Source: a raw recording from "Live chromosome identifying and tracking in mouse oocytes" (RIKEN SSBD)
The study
The authors film single live mouse oocytes in 3D during meiosis I and follow individual chromosomes, asking how chromosome size and position on the spindle relate to segregation errors.

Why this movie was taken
It is one of nine control-IgG oocytes in this set, controls for Trim-Away (antibody-directed degradation) of the cohesin subunit Rec8. Rec8-depleted oocytes are not included. The strain is B6D2F1/J; mouse age, IgG dose and treatment time are unknown. Left: maximum projection of 17 confocal planes 1.5 µm apart; magenta is H2B-SNAP (chromosomes), green is tdTomato-CENP-C (kinetochores), overlap whitish; channel identities are inferred from appearance. Right: transmitted light, middle plane, same field. Each panel is 30.4 µm wide and shows only part of the oocyte. 200 frames, 3 min apart according to the archive, 0 to 597 min; time 0 is the start of recording, and no clock is printed. The stack was apparently top-hat filtered and registered, so black edges shift and travel through the cell is not shown directly. The spindle is unlabelled and may lie at any angle. Contrast is fixed, without bleach correction.

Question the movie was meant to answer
How do the chromosomes and their kinetochores move, arrange and segregate over the recording in a control oocyte?

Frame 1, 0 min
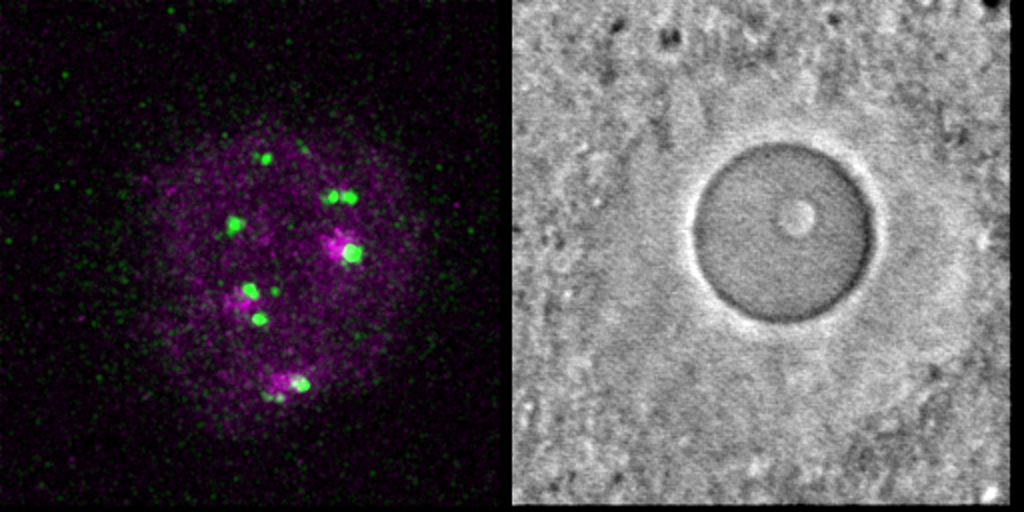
The oocyte is still in prophase I arrest, with its nucleus, the germinal vesicle, intact. In transmitted light, smooth nucleoplasm gives way to granular cytoplasm, and the sharp disc about 10 µm across within it is the nucleolus, containing a small vacuole-like inclusion. H2B-SNAP is mostly a faint haze across the nucleus, so the chromatin is largely decondensed. Its few brighter patches lie beside CENP-C foci and are probably chromocentres, clusters of pericentromeric heterochromatin. Only about ten CENP-C foci are distinct, far fewer than the 40 kinetochores expected, so many centromeres are probably clustered or overlap in projection.

A mouse oocyte carries 20 bivalents, each a pair of homologs linked by crossovers and by cohesin along the sister arms. Normally, Cdk1 activation dissolves the nuclear envelope, chromosomes condense, and a spindle assembles without centrosomes. Each homolog's two sister kinetochores act together, so the bivalent is pulled toward opposite poles. Separase then cleaves Rec8 on the arms, freeing the homologs, while protected Rec8 near centromeres keeps sisters paired.

Control IgG should leave Rec8 intact, so this oocyte supplies the baseline: how bivalents gather, align and separate when cohesion is normal. No spindle-driven arrangement exists yet.

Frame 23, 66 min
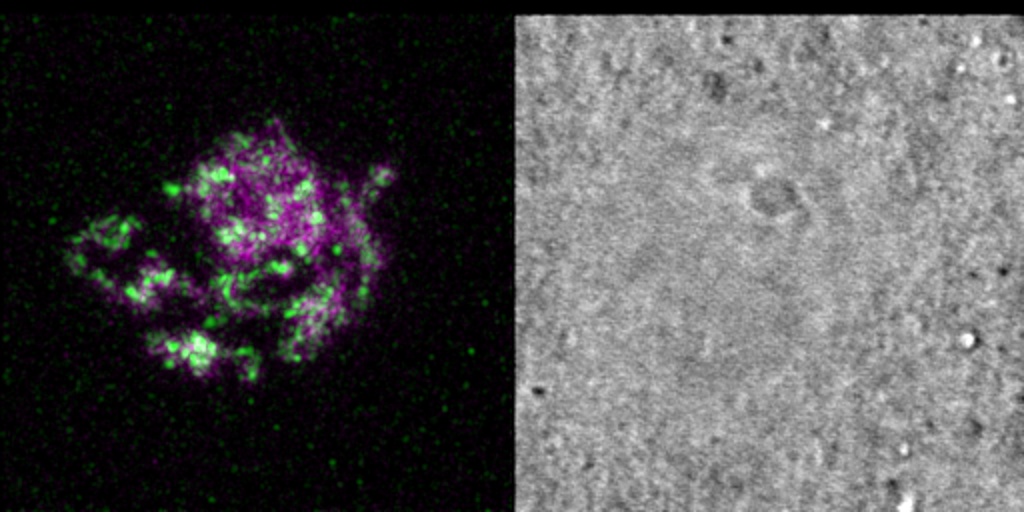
The oocyte has resumed meiosis: its nuclear envelope has broken down and its chromatin is condensing. Until 51 min the nucleus keeps a sharp border and a nucleolus about 10 µm across, with the chromatin drawing in around it. At 54 min H2B-SNAP gathers into strands, the nucleolus has shrunk to about 9 µm, and the weak CENP-C haze outside the nucleus falls, which suggests that the envelope is becoming leaky. By 57 min the nucleolus has collapsed to a blurred remnant 3–4 µm across, and by 60 min the smooth nucleoplasm has lost its border with the granular cytoplasm. Rising Cdk1 activity probably drives these changes, with the decisive step taking only 3–6 min.

Condensed chromatin still forms a shell around the nucleolar remnant, with other strands arching alongside, so chromosomes keep their nuclear arrangement and bivalents are not yet separable. From 60 to 66 min CENP-C brightens into many small spots along the chromatin. Centromere clusters are probably dispersing, but the spots seem too numerous to be kinetochores alone. Cytoplasmic tdTomato-CENP-C has probably reached the chromatin, as the timing of the lost haze would fit. No spindle-like alignment is visible.

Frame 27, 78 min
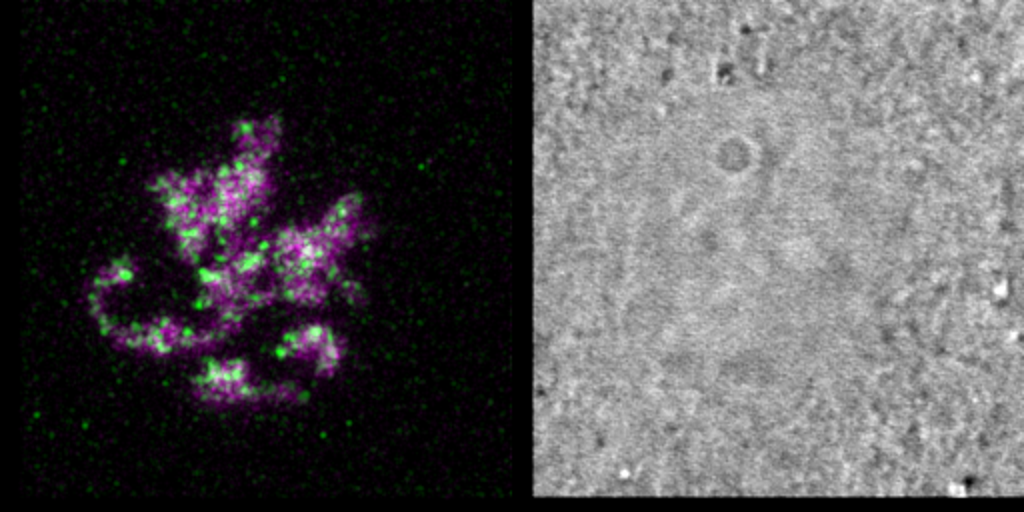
Chromosomes are condensing further and leaving their nuclear arrangement. The chromatin shell around the nucleolar remnant is still rounded at 72 min but has opened by 75 min, and by 78 min H2B-SNAP forms thicker masses and curved strands with clearer gaps between them. The remnant is still about 2.5 µm across and now appears to lie in a notch at the chromatin's edge, although it is seen in one plane and the chromatin in projection. Chromatin has therefore let go of the nucleolar surface before the remnant has dissolved.

Shortening of chromosome arms, probably driven by condensin under high Cdk1, could pull the shell apart; early microtubules or actin might also tug on it. The whole group still spans roughly 17 µm, so chromosomes are reorganising locally rather than gathering on a spindle. CENP-C keeps its dense speckle along the chromatin, with only a few brighter foci, so kinetochore pairs and individual bivalents still cannot be identified.

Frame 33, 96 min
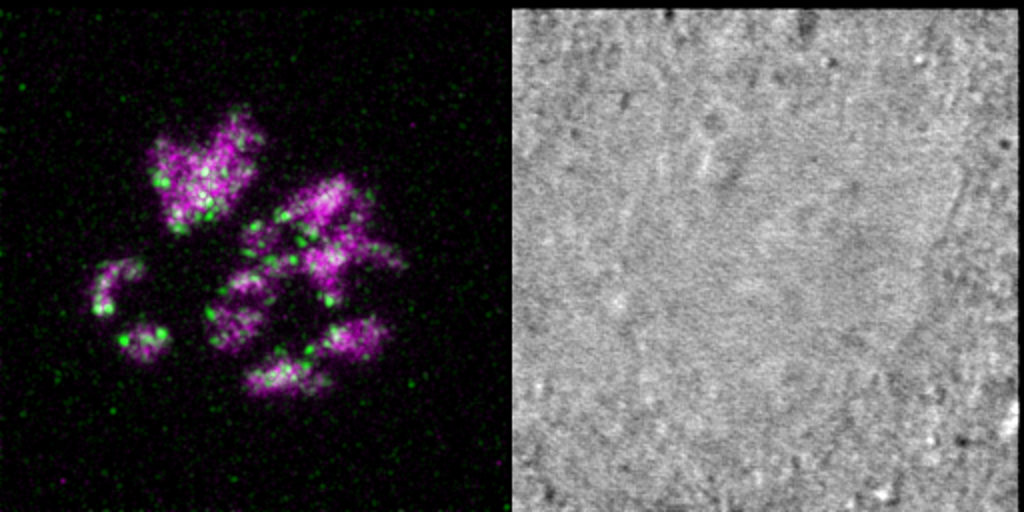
Individual bivalents are beginning to emerge as the chromatin compacts and its tangled masses come apart. The long curved strand at the edge of the group is continuous at 81 min but split by 84 min into a C-shaped piece and a small body. These are probably neighbouring bivalents that lay end to end and drew apart as each shortened. By 90 min a clear gap also isolates the large mass nearest the nucleolar remnant, and the central mass then loosens into smaller bodies.

By 96 min the small body is about 2.7 µm long, with a CENP-C focus near either end. That fits one bivalent, since mouse centromeres lie at chromosome ends and the two homologs' kinetochores should face apart, although projection could mimic this. CENP-C foci now stand out better from the arm speckle.

The remnant shrinks to little more than 1 µm, unless it is leaving focus. The group still spans 18–19 µm without alignment, so local condensation explains the change better than spindle pulling, though early microtubules could contribute.

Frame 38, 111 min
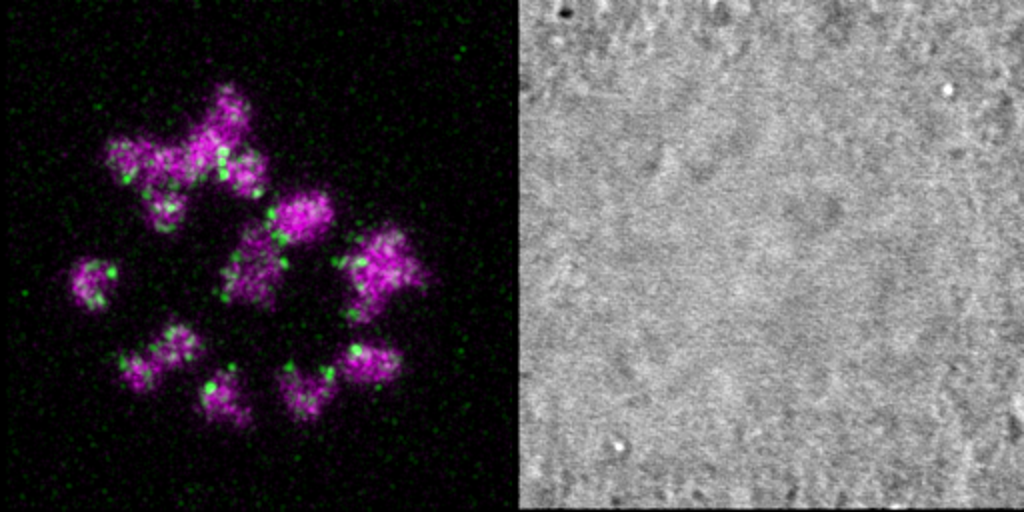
Bivalents are now both separating and spreading outward, so local condensation no longer explains everything. The group widens from about 18.5 to 21 µm, leaving a chromatin-poor area beside the central mass. Between 99 and 105 min the strand linking the central and right-hand chromatin parts where bright CENP-C foci lay, and a neighbouring body moves from near the centre toward the edge. The long lower chromatin piece divides by 105 min into two compact bodies, while the C-shaped one curls into a ball. The large mass holds together longest, becoming lobed only by 108–111 min.

Several peripheral bodies, especially the lower pair, carry their brightest CENP-C foci on the side facing inward. In other mouse oocytes, a central microtubule mass engages kinetochores while chromosome arms are pushed outward; something similar is probably starting here, although microtubules are unlabelled. Foci on some bodies shift between frames, so stable bipolar attachment is unlikely. The nucleolar remnant is no longer clear in this plane.

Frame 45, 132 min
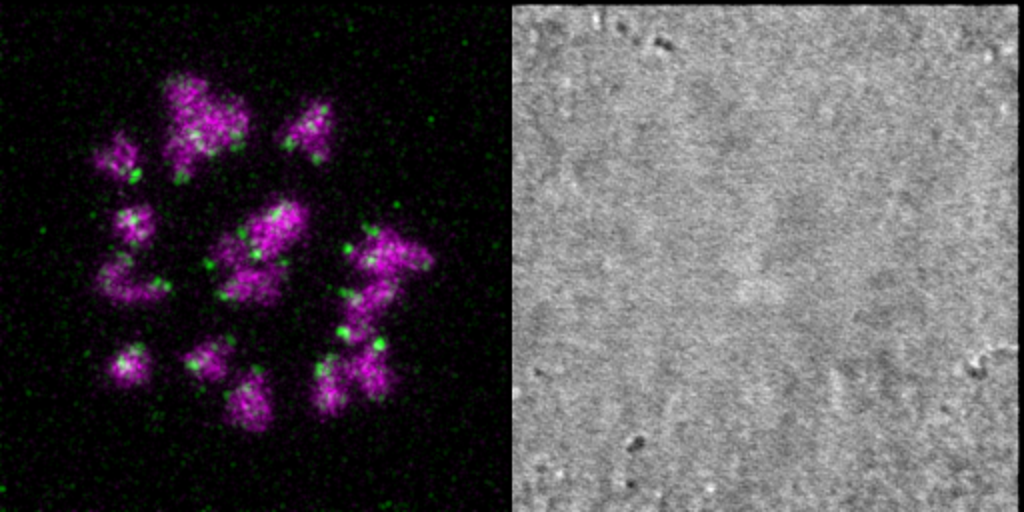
The bivalents have stopped spreading and are arranging around a shared centre, with their kinetochores turned inward. By 114 min two bodies leave the upper cluster, one moving outward beside it and one dropping toward the left. By 126 min the lower-left mass has parted into two bodies, and the right-hand mass then stretches into smaller pieces. The group nevertheless stays about 20–21 µm across.

Around most of this ring, bright CENP-C foci lie on the inner edges, and at 129–132 min a left-hand bivalent extends a CENP-C-tipped projection inward. This strengthens the case that a central microtubule ball is drawing kinetochores inward while its growth, or motors on chromosome arms, hold the arms out. Inward-facing kinetochores argue against bipolar attachment as yet.

The central mass persists, reshaping into two or three lobes. It may be bivalents above or below the ball, so the chromosomes could form a shell rather than a flat ring; the projection cannot decide. No spindle axis is evident.

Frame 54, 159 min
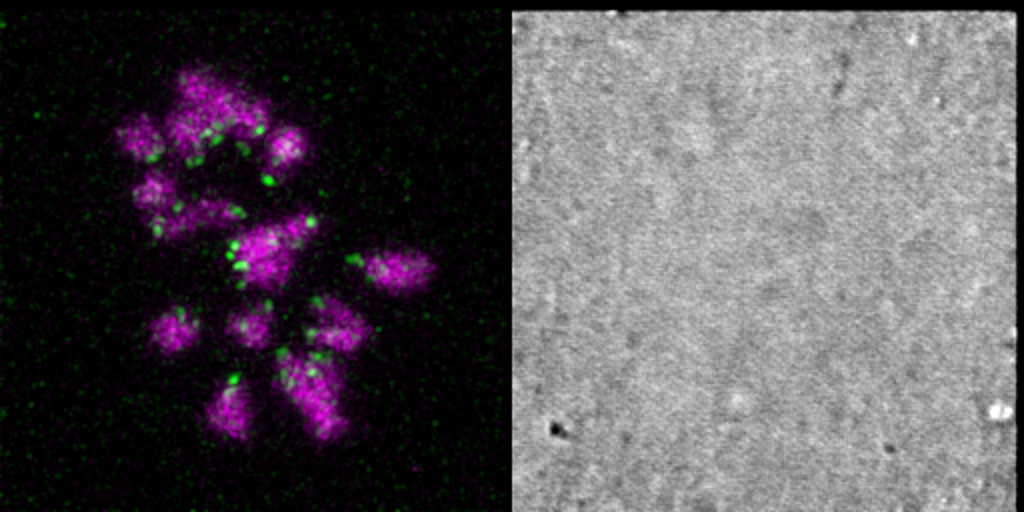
The bivalents are still being pulled about individually, and the group is narrowing without lining up: its shorter dimension falls from about 19 to 16 µm, while its longer one grows only from about 22 to 23 µm. The left-hand bivalent's inward projection lengthens until it meets the central mass by 141–144 min, overlaps it at 150 min, and is clear again by 159 min. It is now a bar about 5 µm long with CENP-C foci near both ends. It may be a bivalent briefly stretched by opposing pulls, but two overlapping bivalents could look alike.

The right-hand chain holds until 150 min, then parts by 156 min into an outer body with its kinetochores leading inward and a C-shaped one beside it.

Upper bivalents close around a chromatin-poor pocket that many of their CENP-C foci face, while several lower ones point toward the group's middle. One ring with a single centre was therefore too simple; the unlabelled microtubule mass may be irregular or starting to elongate, although a shell turning in the view could narrow in the same way. Mixed kinetochore directions still argue against widespread stable biorientation.

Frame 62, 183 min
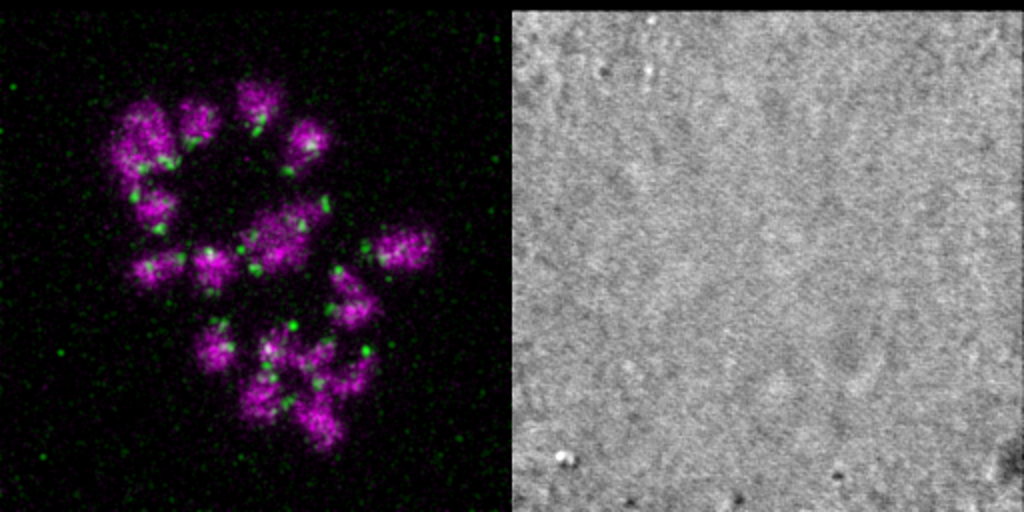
The bivalents are becoming individually resolved around an enlarging chromatin-poor space, still without alignment. The upper cluster turns lobed by 168 min, releases one body by 174 min and another by 180–183 min. Its remainder closes up with a left-hand neighbour. Most CENP-C foci on this arc still face the pocket, which widens from about 4 to 6 µm, as expected if an unseen microtubule mass is growing there.

The central mass broadens toward the left from 168 min and sheds a compact body by 180 min. The neighbouring bar shortens from about 5 to 3 µm, which fits a stretched bivalent relaxing after losing an attachment, although tilting could look the same. Below, bivalents draw together as their mass loosens into several bodies.

About 16 bodies are now distinct, the largest probably still holding several of the 20 bivalents. Foci also face a second gap below the centre, so one shell crossed in projection by central bivalents is as plausible as the irregular mass suggested at 159 min.

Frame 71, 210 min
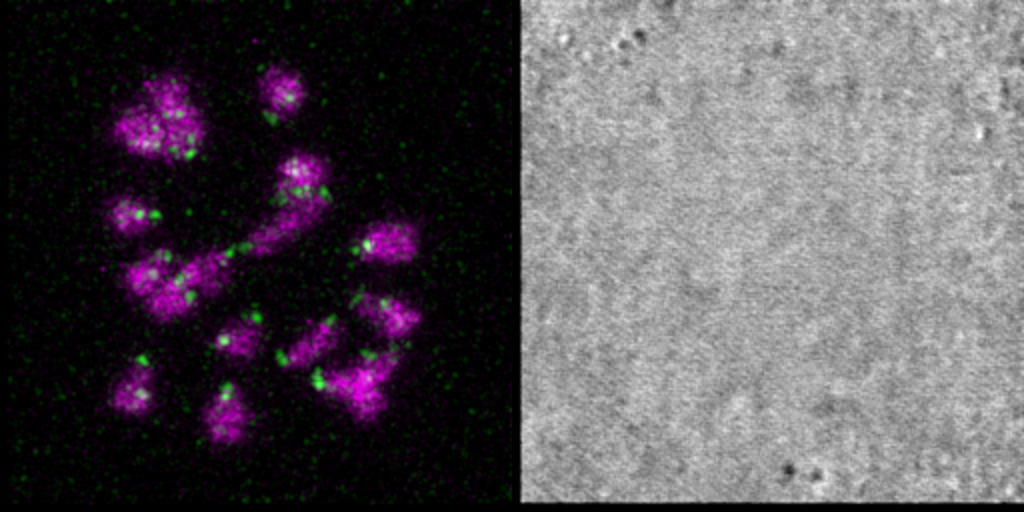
The central mass is now resolving into bivalents, while those around it spread into a rounder shell with kinetochores turned inward. From 183 to 198 min the mass elongates to about 8 µm. CENP-C foci mark a junction along it by 201–204 min, and by 210 min it has parted there. One half reaches a left-hand cluster. The other thins into a bar 5–6 µm long with foci near both ends, its upper end meeting an inward-moving neighbour. This is probably end-to-end bivalents pulled apart, with one perhaps under tension.

Below, the crowded bivalents part from 192 min and move outward. Most peripheral foci, below, left and right, now face the group's middle, which favours one microtubule-filled shell crossed in projection by central bivalents. A short lower bar also carries foci at opposite ends by 204 min, possibly early biorientation, though neither bar proves it. Not every bivalent is spreading: the upper-left group lobes at 198 min, then closes into a trefoil. No common spindle axis has appeared.

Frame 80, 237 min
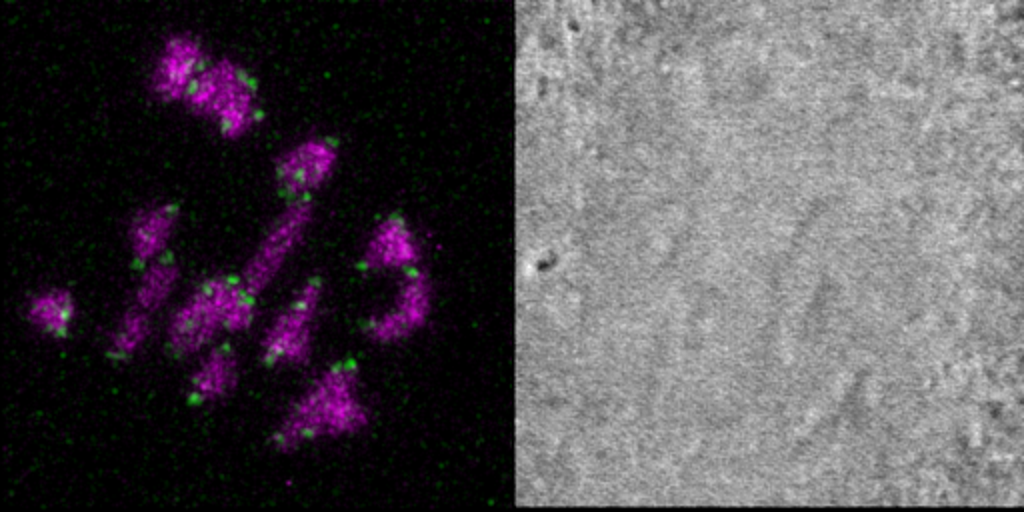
The microtubule mass is probably becoming a bipolar spindle, because several bivalents now lie parallel and appear stretched along one direction. Until about 216 min most kinetochores still face the group's middle, although the trefoil loosens and the lower bivalents regroup into an end-to-end chain. From 219–225 min that inward preference is lost, with CENP-C foci about equally on inner and outer sides, as expected if homologous kinetochores start to be pulled in opposite directions. A left-hand bivalent lengthens from about 4 to 6 µm by 228 min. By 237 min the left-hand, central and lower bars, along with two shorter bodies, share nearly the same tilt, and several carry CENP-C foci at both ends.

This agreement makes opposing poleward pulls more likely than chance tilting, so biorientation is probably beginning, though attachments may be transient. Faint streaks along nearly the same direction in the granule-poor cytoplasm could be spindle structure.

Bivalents remain scattered along this axis, not gathered at an equator. The upper group and a curved right-hand bivalent are not aligned with it. An isolated body at the left edge cannot be traced confidently; none is visible there at 234 min.

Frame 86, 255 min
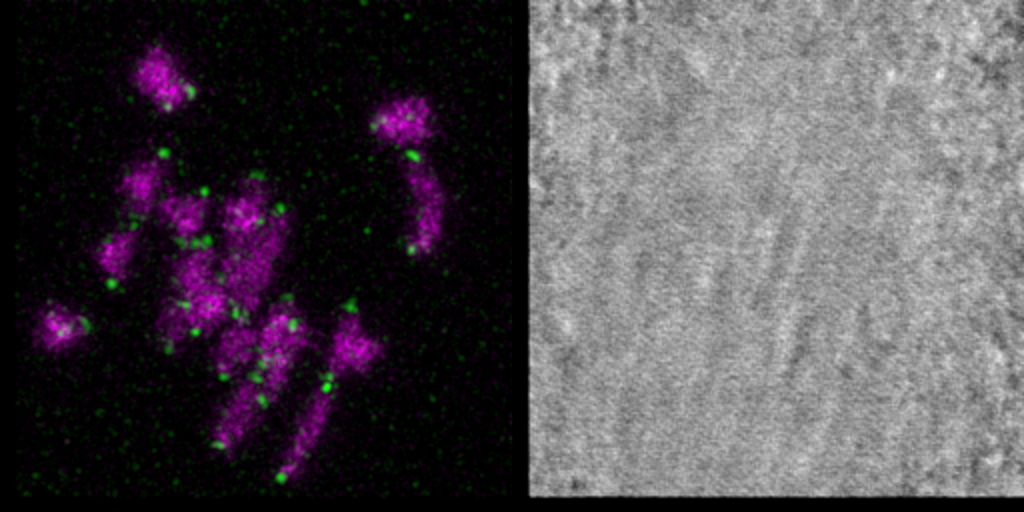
[255 min] Biorientation is spreading, and many bivalents are being drawn into a central group, although this is not yet a metaphase plate. The upper group parts by 240 min into three bodies. By 246 min two have moved inward, while the third stays apart. The long central bar loses its isolated form as neighbours crowd around it. Below, a bar pulls clear of its neighbour by 240 min, shortens briefly, then reaches about 6 µm with CENP-C foci near both ends. The curved right-hand bivalent straightens by 252–255 min into a similar bar.

Broader streaks in the granule-poor cytoplasm run roughly along these bars, strengthening the case for a bipolar spindle. Congression is probably driven by motors and by kinetochore microtubules.

The left inward-moving body lengthens by 249 min and parts by 252 min. CENP-C foci near the gap favour two overlapping bivalents over early homolog separation, but the projection cannot decide. Three outlying bodies carry foci mainly on their inward sides, so they probably still lack biorientation.

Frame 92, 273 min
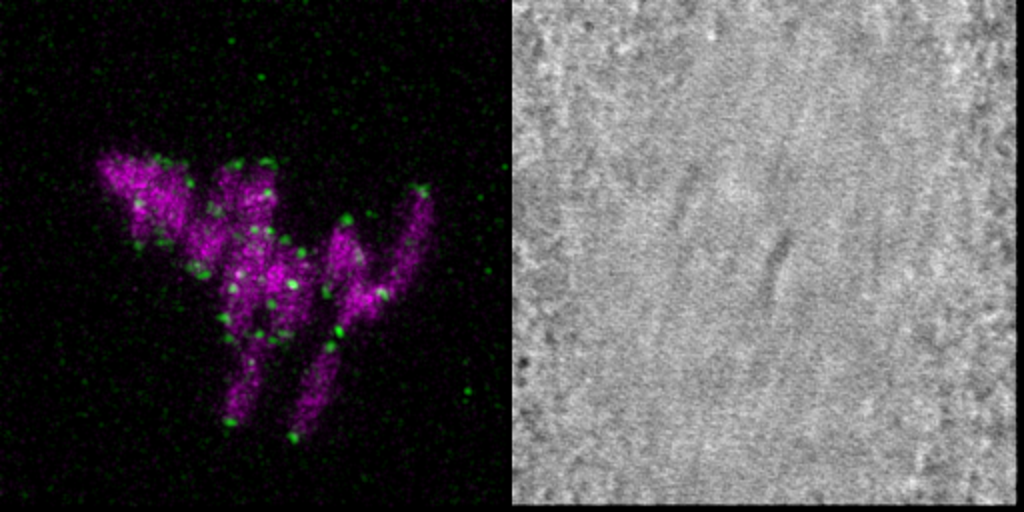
The bivalents are congressing into a band across the presumed spindle, so a metaphase plate is beginning to form. All three outlying bodies move inward: the two on the left join the group's edge by 261–264 min, while the upper-right one crosses about 10 µm relative to the lower-right body by 267–270 min. Its CENP-C foci, mainly on one inward side before, lie nearer opposite ends by 264 min, which suggests that it gained biorientation as it congressed. Motors on arms and kinetochores probably drive this movement.

The chromosomes' spread along the bars' shared axis falls from about 23 to 17 µm. The band runs roughly perpendicular to that axis, with many CENP-C foci along both faces, as expected when homologs face opposite poles. Alignment is incomplete: two bars about 5–6 µm long still project from the lower face and another from the right end, so these bivalents are probably under tension but off the equator.

The left body that had parted looks continuous at 258 min and divided again at 261 min, further arguing against lasting homolog separation.

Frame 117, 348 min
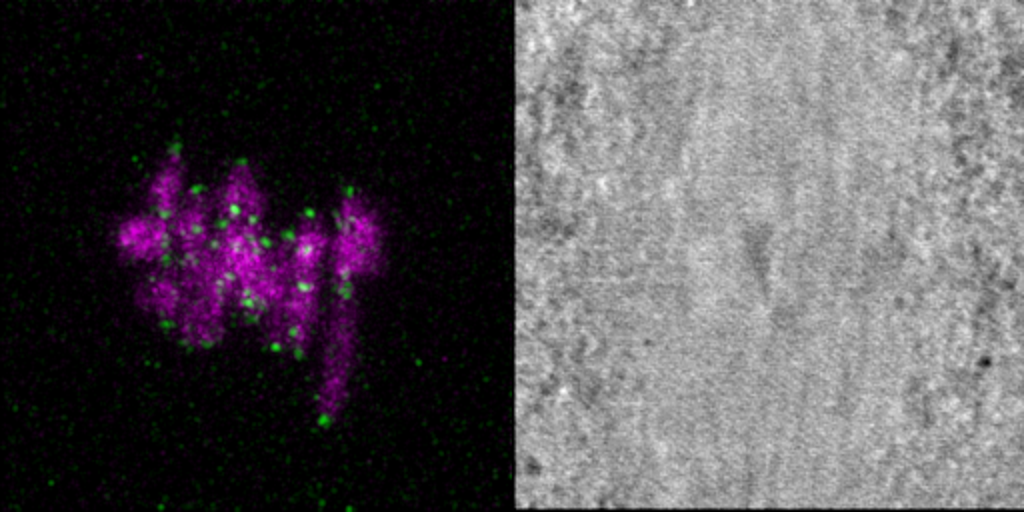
The bivalents are settling into a metaphase-like band, but individual ones are still pulled out of it and drawn back. The right-hand bar moves away toward the upper side from 282 min, jumping about 4–5 µm between 285 and 288 min, when it lies clear of the band. It has come back to the band's edge by 297 min, lies alongside its neighbours by 312 min and sits as a compact body by 324 min. Of the two lower bars, one joins the band by 285 min. Two central bars project downward at 324 min and are largely pulled in by 336 min. The axial spread peaks near 23 µm at 288 min and falls to about 12–13 µm at 336 min.

Opposing forces on homologous kinetochores probably cause these excursions, with motors recentring the bivalents. Fine streaks now run across the band through granule-poor cytoplasm, which fits an elongating spindle.

Between 336 and 348 min a lower-right bar lengthens from about 6–7 to 8 µm, with CENP-C foci near both ends. It is probably one bivalent under strong tension, still held by crossovers and arm cohesin, though overlapping neighbours could add length. No homolog separation is evident.

